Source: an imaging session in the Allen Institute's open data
# Slow to rise with arousal: VIP interneurons in four visual areas of a mouse that barely ran

VIP interneurons are usually described as the cells that bring arousal into the cortex. The animal stirs, they fire, and they lift inhibition from their neighbours. In this mouse their activity took seconds to build. When she shifted on her wheel, the VIP cells began to rise with the movement, but most of their rise came about two seconds behind her pupil's. After a reward they took six seconds to peak. In front of a blank screen, the start of arousal briefly turned about a quarter of them down.

Two accidents made this visible. The mouse almost never ran, so sustained locomotion did not swamp the cells. She also abandoned her task after 16 minutes, then spent three quarters of an hour alternating between stillness and brief, well separated bouts of arousal.

## The circuit and the experiment

VIP cells, named for the vasoactive intestinal peptide they contain, are inhibitory neurons that mainly inhibit other inhibitory neurons. Their chief targets are somatostatin cells, which restrain pyramidal cells and also inhibit VIP cells in return. Earlier work shows that locomotion activates VIP cells in visual cortex (Dipoppa et al., 2018) and that high-contrast patterns suppress many of them (Millman et al., 2020). Their activity therefore reflects a contest between the animal's state and what it sees.

This session followed 130 VIP cells in a six-month-old female, 133 to 225 µm deep, in layer 2/3. There were 41 in primary visual cortex (V1), 26 each in the lateral areas LM and AL, and 37 in the anteromedial area AM. Another 22 signals were set aside as probable faint copies of cells at the other imaging depth. Activity is given as the percentage by which a calcium indicator's fluorescence exceeded its baseline (ΔF/F), which reads a few percent even in a quiet cell. Pupil diameter is given relative to its resting size, the median after she quit.

Natural images flashed for a quarter of a second every three quarters of a second, and licking when the image changed earned water. About one flash in twenty was omitted. She had been trained on a different set of images, and this was her fourth session with the present set of eight. Five minutes of grey screen came before and after the hour of flashes, and a short repeated film came last.

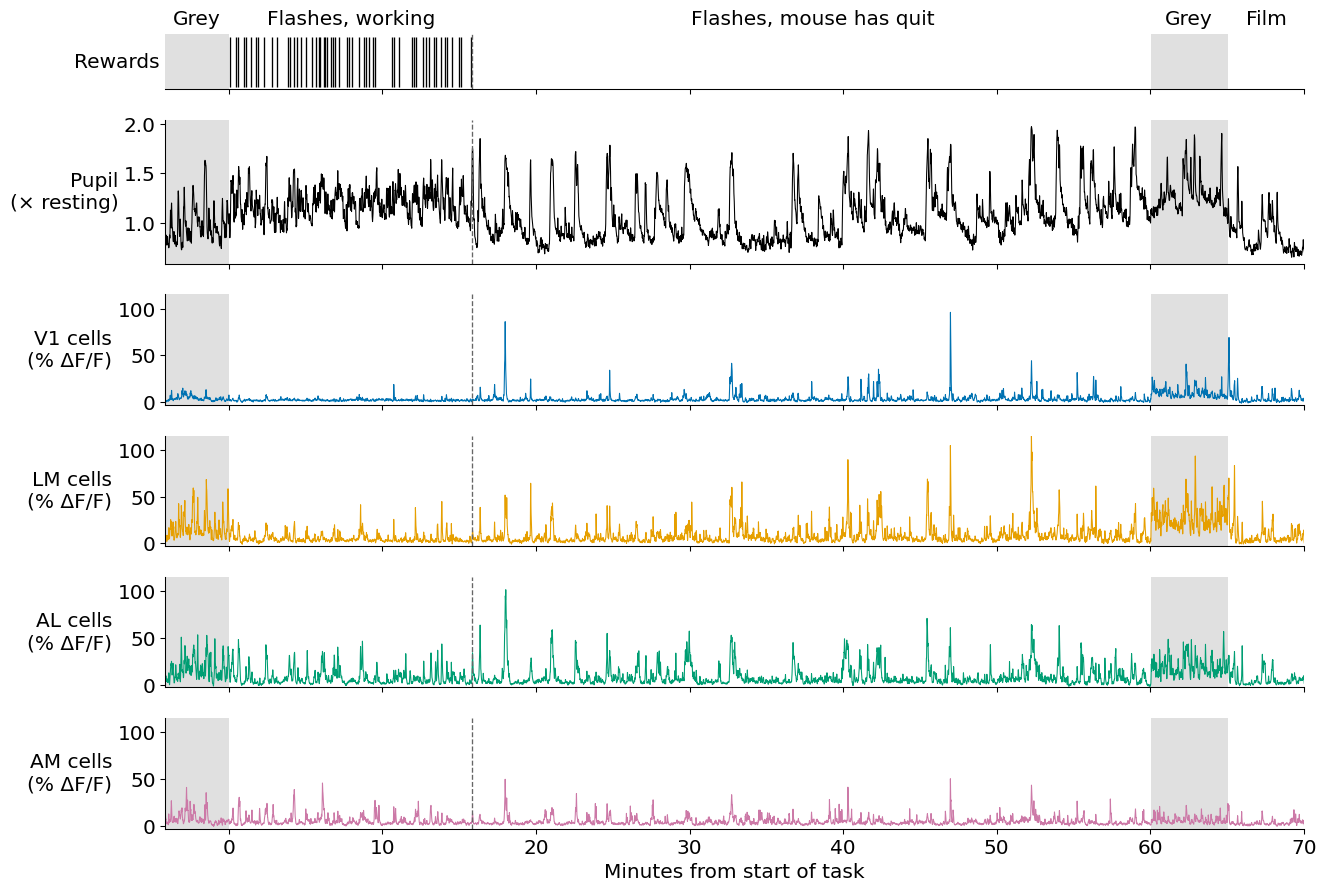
The mouse caught 50 of 73 changes in the first 16 minutes and none of the remaining 262. Her speed exceeded 5 cm/s for only 0.4% of the hour. VIP cells averaged 4.9% while she worked and 5.9% after she quit, and were most active on the grey screens (10% and 14%). Drifting focus changed the resting brightness of more than half the cells at least twofold, so small differences between early and late are uncertain.

VIP cells are known to be driven by novel images, but to be suppressed by familiar ones and to ramp up when a familiar flash is omitted (Garrett et al., 2020). By this fourth exposure the familiar pattern prevailed. Omissions raised activity in 94 of the 130 cells and lowered it in none. The 33 cells that rose by more than 5 percentage points are called gap cells below.

## 1. VIP cells start with a movement but build slowly

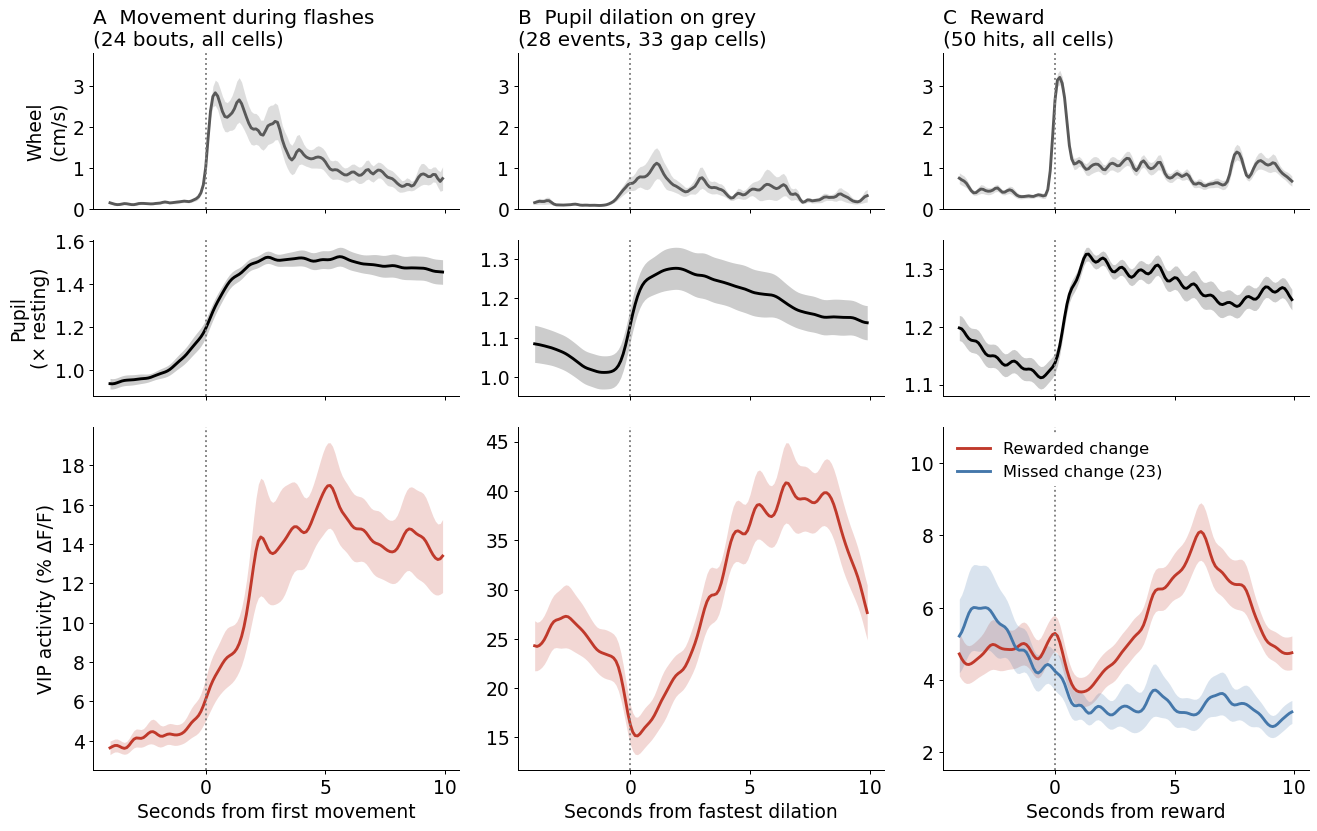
After quitting, the mouse made 24 distinct bouts of movement, typically five seconds of shuffling every minute and a half (panel A; shading is the standard error). Her pupil began to widen more than a second before the wheel moved, and was halfway to its peak 0.2 seconds after the first movement. VIP cells showed no reliable rise over the two seconds before she moved. In the first second of movement they gained about three points, with roughly a third of the cells taking part. They reached half their peak at 1.7 seconds and peaked at about five, having climbed from 4% to 17%. By then the movement was subsiding.

Measured at half-peak, the cells trailed the pupil in 22 of the 24 bouts, by a median of 2.2 seconds. The order in which they were recruited repeated only weakly from bout to bout. The delay is not a clock error, because the small displacements of the brain coincided with the wheel's movements. Nor is it simply a slow indicator, since firing inferred from the onsets of calcium transients built up about as slowly.

Noradrenergic and cholinergic axons in cortex both become active before a mouse starts walking, and the cholinergic ones stay active through long dilations (Reimer et al., 2016). The VIP cells here behaved as though they needed that sustained drive to accumulate. This is an inference, and an early rise in firing too small to show in calcium could have been missed.

## 2. On a blank screen, arousal first suppresses the gap cells

During flashes most VIP cells were so quiet that a decrease would be hard to see. On the grey screen the gap cells were continuously active, and there the start of arousal had the opposite sign to the expected one (panel B). Across 28 rapid pupil dilations, their activity fell from 26% to 16% in the second after the fastest widening. None of 3,000 sets of randomly chosen moments gave so deep a dip. The other cells fell by less than a point on average.

The dip appeared in 23 of the 28 dilations, in 28 of the 33 gap cells, and in both grey periods, though it was only about half as deep in the first. The gap cells had been picked by their omission responses, so their selection did not build it in. Movement of the brain out of focus is an unlikely cause. The dip was at least as large in the 11 dilations with almost no wheel movement, and bright cells that were not especially active on grey dimmed by less than one point.

Between four and eight seconds later the gap cells rebounded to an average of 38%. Unlike the dip, this overshoot belonged to the larger dilations that came with movement. After those, activity ended about 17 points above where it had started. After dilations in a still mouse, it merely recovered.

One possible mechanism is that the onset of arousal first recruits an inhibitor of VIP cells, perhaps the somatostatin cells, and that slower excitation overcomes it if the arousal is strong. The same inhibition could contribute to the slow rise during flashes. Alternatively, a widening pupil might brighten the retinal image and act as a weak suppressive stimulus. That fits less well, because the dip began with the first hint of widening and was no deeper for large dilations than for small ones.

## 3. Reward is followed by a slow swell, with little fast response

During early learning of an auditory task, reward rapidly activates most VIP cells across the cortex, although slower responses are common in V1 (Szadai et al., 2022). This trained mouse showed little of the fast response (panel C). Population activity was 4.8% before the image change and 4.9% in the half second after reward. Twenty cells did brighten by about two points, but the surrounding tissue brightened too and the brain moved with the licking, so that signal is doubtful.

Activity then sagged for a second or two. It sagged similarly after missed changes, so the new image is the likelier cause of the sag. What distinguished rewarded trials came later. Activity reached 7.1% between four and seven seconds after reward, against 3.4% after changes missed in the same period (p = 0.002). The swell peaked at 6.1 seconds, long after the pupil had peaked (1.5 seconds) and the licking bout had ended (1.9 seconds). The pupil stayed wide, however, and she went on shuffling about twice as much as after a miss. The swell added five points in AL and half a point in V1. Its timing and its preference for AL both match the response to spontaneous movement, so it probably reflects the arousal and fidgeting that follow a reward.

The cells gave no detectable warning of the decision. Their joint activity from just before a change until just before the lick did not distinguish 50 hits from 23 misses in held-out trials (a score of 0.49, where 0.5 is chance). Nor did activity rise before unrewarded licks. With so few trials, and late licks on nine of the misses, a weak choice signal remains possible.

## 4. Strong arousal drives them steeply, most of all in the lateral areas

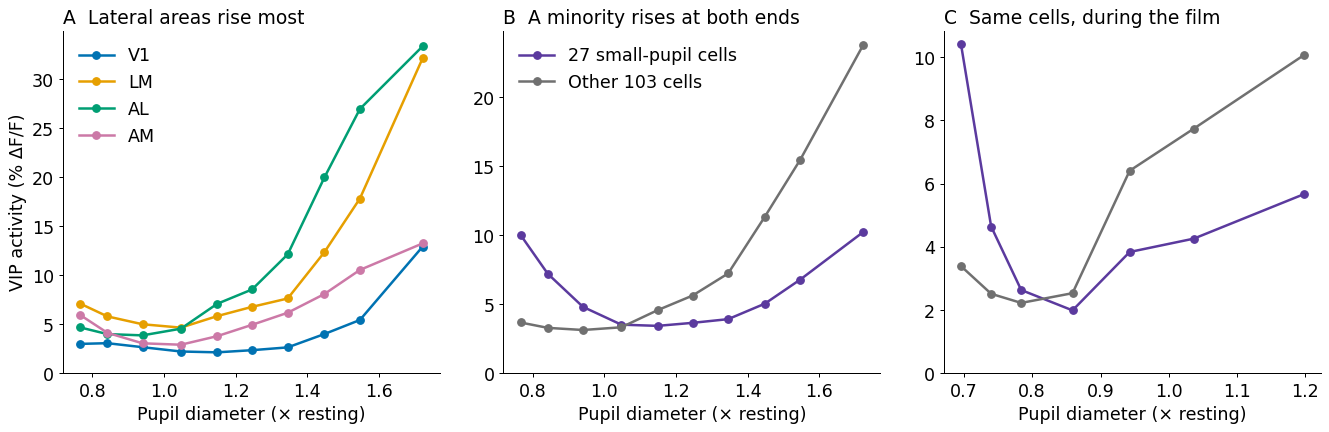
During flashes, average VIP activity stayed between about 3% and 5% from the smallest pupils up to 1.3 times resting size. It then climbed steeply, reaching 20% above 1.6 times resting size (panel A). In all, 106 cells, a similar share in every area, were more active when the pupil exceeded 1.45 times resting size, which it did for only 9% of the hour. The working mouse held her pupil at about 1.2 times resting size, below the steep part of the curve. She could evidently detect image changes with this population close to its floor.

The size of the rise differed widely between areas. AL began to climb early and had already doubled by 1.25 times resting size. Wide pupils added 22 points in AL and 17 in LM, but only 7 in AM and 5 in V1. The lateral areas led at both imaging depths. Their cells were also brighter, which inflates the difference, but they still led by about twofold among cells of similar brightness. The widest pupils nearly always came with movement, and the few occasions without it gave less activity. Arousal and movement therefore cannot be fully separated.

The bend in the curve is what one would expect if each flash suppresses VIP cells and it takes strong state-related drive to overcome that. The indicator's insensitivity to sparse firing probably sharpens the bend. The lateral advantage could reflect stronger input to those areas, but each area was sampled at only one site in one animal.

## 5. A minority becomes active when the pupil is smallest

The flat part of the average hides two opposing trends (panel B). Twenty-seven cells, spread over all four areas, were about twice as active with a small pupil as with a medium one (8.0% against 3.5%). They rose again at the widest pupils, giving a U-shaped curve. The remaining cells, taken together, rose steadily once the pupil passed its resting size.

The preference was a repeatable property of particular cells. Of those that showed it in the first quarter of an hour after she quit, all but one showed it again over the next half hour, against about 40% of the rest. Their number is less certain: counting only brief calcium transients leaves nine clear cases.

The film gave partial support with a different stimulus (panel C). Over the same ranges of pupil size, 15 of the 27 cells were again more active with a small pupil, compared with 12 of the other 103. As a group they rose only at the very smallest pupils, mostly in two bursts during the last minute.

Fine molecular subtypes of cortical interneurons are known to differ in how they follow brain state (Bugeon et al., 2022), and these cells may belong to such a subtype. They might be driven by the synchronous cortical activity of drowsiness. A plainer possibility is that a small pupil admits less light and weakens visual suppression, although that would not by itself explain why only some cells benefit.

## 6. The omission response looks like release from suppression, and it grows early in the session

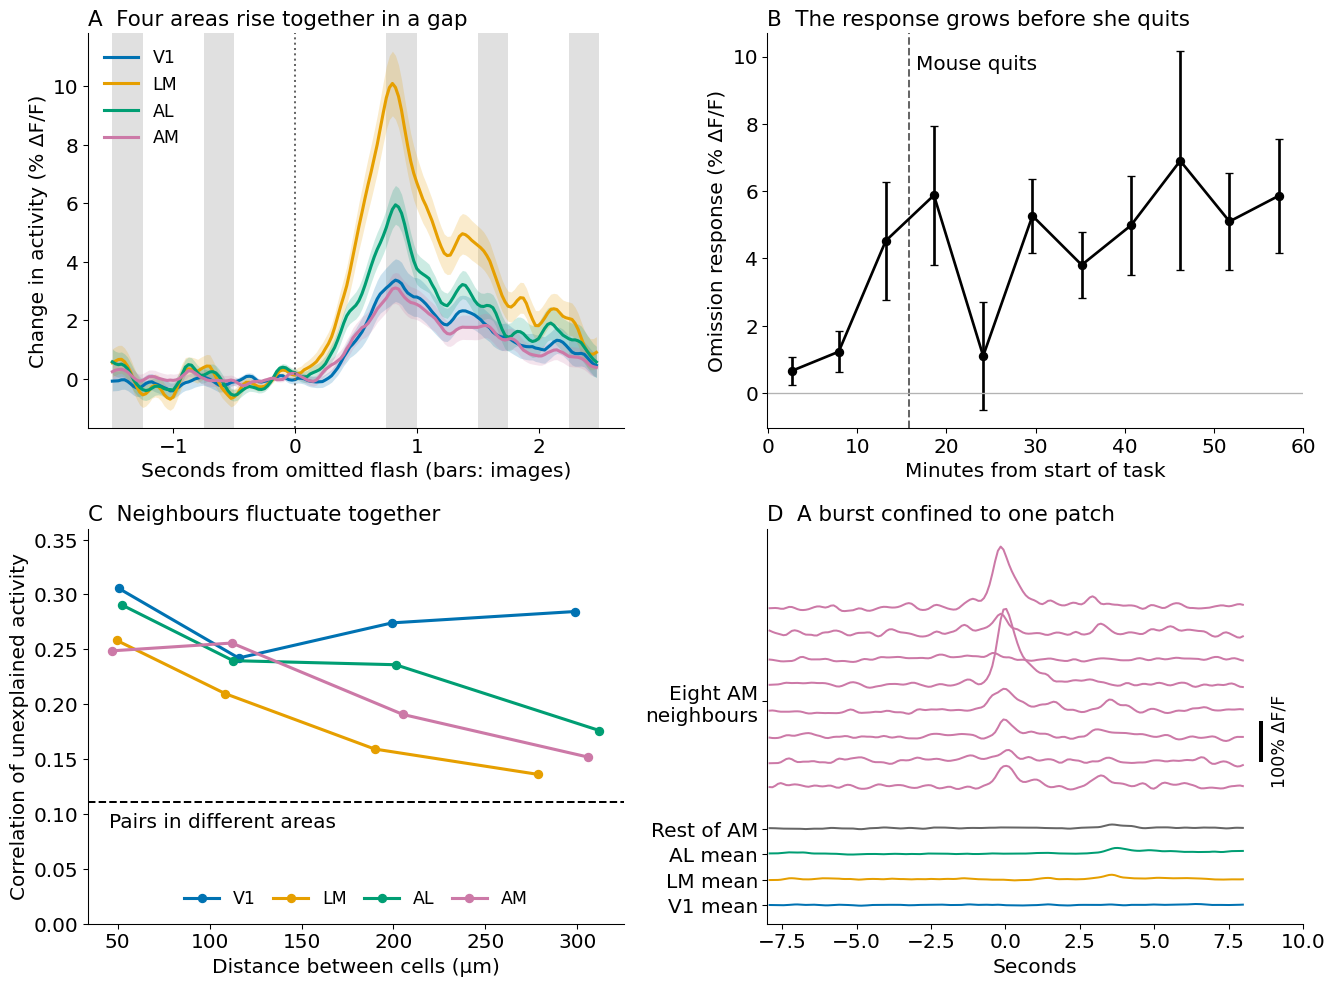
When a flash was omitted, all four areas rose together (panel A). Each reached half its peak between 0.51 and 0.56 seconds after the flash was due, and turned down within about a tenth of a second of the next image. No area clearly led, and the gap cells had little repeatable order, although the next image cuts every ramp short at the same moment and could hide small differences. The response was 8.0 points in LM, 4.6 in AL, 2.7 in V1 and 2.5 in AM. Among cells of similar brightness, the lateral areas again led by about twofold.

These cells did not need a broken expectation to become active. Gap cells averaged 28% on the long grey screens, when no flash was due, and 10% during flashes. Across cells, the omission response correlated with the preference for grey (0.51, or 0.27 after allowing for each cell's signal size). It was barely related to the arousal response (0.19, and no longer positive after the same allowance). The simplest reading is that each image holds these cells down and an omission gives them time to recover. Electrical recordings in the same task likewise found that visual cortical firing ramps through an omission without interruption (Science Advances, 2025).

Recovery alone does not explain how much the response varied. Only 31% of omissions produced a population rise clearly beyond ordinary fluctuation, and the largest tenth supplied half of the total. The biggest recruited 78% of the cells. It came during strong arousal, yet across omissions after she quit, pupil size did not predict the response at all.

The response also grew (panel B). It was 0.7, 1.2 and 4.5 points in successive thirds of the working period, and averaged 4.9 afterwards. The difference between working and not working survived matching for pupil size and excluding licks, and it appeared both in cells that dimmed and in cells that brightened as the focus drifted. It is tempting to credit disengagement, but the growth seems to have begun while she was still catching 64% of changes. That last third held only 16 omissions, three of which supplied most of its response, so the timing is rough. Fading motivation could be responsible. So could a renewed familiarisation with recently learned images over the first ten minutes. One session cannot decide between them.

## 7. Neighbouring cells fluctuate together

Much shared activity remained after accounting for images, omissions, pupil, wheel and brain motion (panel C). These leftover fluctuations correlated at 0.23 between cells in the same area and 0.11 between areas, against zero for time-shifted traces. In LM, AL and AM the correlation weakened with distance. V1 seemed to fluctuate as a whole, but largely because of 14 brief surges, most of them during strong arousal. Without those, its correlation fell from 0.27 to 0.11.

Cells at different depths showed the same pattern, and local sharing survived full subtraction of the surrounding tissue's glow. Among areas, LM and AL were the closest partners: their responses to individual omissions had a rank correlation of 0.67, against 0.30 to 0.49 for other pairs.

One compact group was made up of eight AM cells within about 90 by 150 µm, spread over two depths (panel D). They burst together 32 times during the flashes. Half of those bursts came without an omission or strong arousal. In these, typically five of the eight cells took part and the group reached about 60%, while the other three areas stayed near 6%. The bursts depended on what she saw. The group favoured the same three images in both halves of the session, and nearly nine in ten of these local bursts came while one of the three was being shown. Yet the group was just as coherent on the grey screen (a correlation of 0.34, against 0.19 among other AM cells), so it did not need images to act as a unit. It was singled out after inspection, and how common such groups are is unknown.

Shared input from nearby pyramidal cells could bind such a group and give it its image preference. Mutual excitation could also bind it, since some VIP cells release acetylcholine onto other VIP cells (Granger et al., 2020). Either would allow inhibition to be lifted from one small patch of cortex at a time.

## What this suggests

In this mouse, VIP cells expressed three influences on different scales. Images suppressed them within a fraction of a second, in all four areas at once. Strong arousal with movement excited them over several seconds, most strongly in LM and AL, and on a blank screen the gap cells dipped first. Neighbouring cells shared further activity, and at least one small group burst locally during particular images. A reasonable guess is that in a nearly stationary animal VIP cells help to sustain an aroused cortical state that something else has started. Somatostatin and pyramidal cells were not recorded, so the disinhibition that would follow is inferred from other work.

Sources: Dipoppa et al., Neuron 2018 (PMC5946730); Millman et al., eLife 2020 (PMC7591255); Garrett et al., eLife 2020 (PMC7043888); Reimer et al., Nature Communications 2016 (PMC5105162); Szadai et al., eLife 2022 (PMC9683790); Bugeon et al., Nature 2022 (PMC9279161); "Diversity of omission responses to visual images across brain-wide regions", Science Advances 2025 (PMC12094227); Granger et al., eLife 2020 (PMC7360370).

